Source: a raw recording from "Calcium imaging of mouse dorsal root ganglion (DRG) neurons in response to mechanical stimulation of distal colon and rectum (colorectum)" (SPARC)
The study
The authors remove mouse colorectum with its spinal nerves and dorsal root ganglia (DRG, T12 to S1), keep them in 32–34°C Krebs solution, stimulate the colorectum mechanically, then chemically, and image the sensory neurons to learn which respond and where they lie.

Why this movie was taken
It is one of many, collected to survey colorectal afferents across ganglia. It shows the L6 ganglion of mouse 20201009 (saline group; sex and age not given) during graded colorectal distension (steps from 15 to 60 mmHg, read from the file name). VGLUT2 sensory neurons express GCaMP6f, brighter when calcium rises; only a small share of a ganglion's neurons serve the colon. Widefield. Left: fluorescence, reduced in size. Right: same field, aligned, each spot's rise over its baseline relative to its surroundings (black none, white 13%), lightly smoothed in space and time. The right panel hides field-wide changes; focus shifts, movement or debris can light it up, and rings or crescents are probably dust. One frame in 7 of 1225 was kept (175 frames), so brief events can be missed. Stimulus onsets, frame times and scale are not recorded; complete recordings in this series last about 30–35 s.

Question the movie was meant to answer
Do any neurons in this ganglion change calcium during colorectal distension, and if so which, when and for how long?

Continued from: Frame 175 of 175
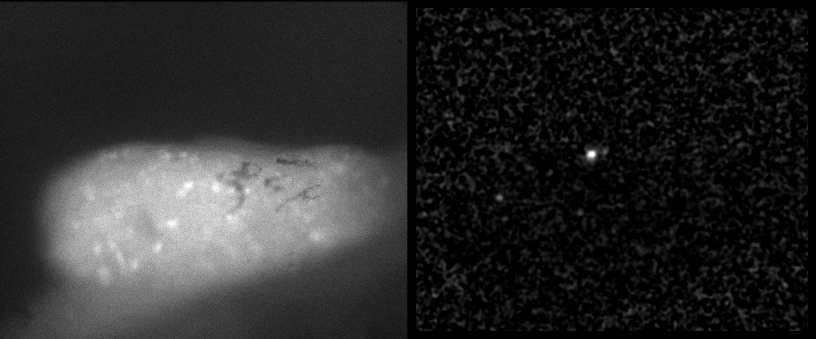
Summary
L6 sensory neurons send one axon branch to the periphery and another to the spinal cord. Stretch of the colorectum should open mechanically gated channels, and the resulting spikes can bring calcium into the soma, where GCaMP6f reports it. Times assume a recording of about 33 s.

Most labelled neurons stayed quiet. The ganglion itself was displaced four times in one direction, each time further, held for about 4.5 s and released: near frames 8–31, 41–64, 73–96 and 105–128. Related published work used four distension steps of 15–60 mmHg, each 5 s (PMC6513768), so these pulls very probably mark the steps. Two sharp mid-ganglion signals, high before the first pull, faded over 6–9 s. A weak upper-margin cell toward the blunt end was raised through the second pull. During the third, an upper-ganglion cell, one among the capsule marks and one near the blunt end rose together within about a second. The blunt-end cell fell when the pull ended; the capsule-mark cell fell to about half; the upper cell stayed high for over 10 s, then faded by the end. No new group joined in the fourth pull. About 2 s after it ended, an upper-margin soma rose and stayed high, while a lower mid-ganglion partner rose weakly and faded.

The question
Yes for calcium changes, probably for distension. The best candidates are the three cells that rose with the third pull: the blunt-end cell (frames 79–105, falling as the pull ended), the capsule-mark cell (79–165, strongest at 88–105) and the upper-ganglion cell (about 75–175). They kept their places in the tissue and rose after the ganglion had reached its new position, so focus change or particles are unlikely. The blunt-end cell matches the pull best, but did not respond strongly to the larger fourth one. The other two outlasted the pull, so they are not simply pressure-locked. The weak cell raised at 43–65 is a possible responder to the second pull. The upper-margin soma (about 138–175, unfinished) and its partner (about 139–170) very probably changed calcium, but began after the last pull and are poor candidates for a direct response. The pressures were not recorded, so cause remains inferred.

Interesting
1. The ganglion's own movement may serve as a stimulus record. A second recording of this ganglion, centred on other cells, shows growing pulls too, and several neurons there rise and fall with them; an L2 ganglion of the same mouse did not move. Confidence is high that the pulls reflect distension, lower for the pressure of each. A synchronised pressure log would test this. Nerve traction could also excite axons directly; pulling the nerve without distending would separate these.

2. One cell beyond the capsule marks, toward the tapered end, lit repeatedly at one place (about frames 1–10, 39–55, 88–98 and 101–157), whether the tissue was displaced or at rest. It is probably a neuron firing in bursts, perhaps spontaneously. The same site lit in the second recording. Confidence is moderate. A no-stimulus recording would test it.

3. The upper-margin soma was faintly raised in frame 1 and rose strongly only after the last pull. It could be firing spontaneously, or responding late to stretch or to a colorectal contraction. Confidence is low. A small weak signal beside it in frame 175 need not mean coupling, since a similar one appeared near frames 94–105 while the soma was quiet. Longer recordings after the last step, with wall tension measured, would test this.

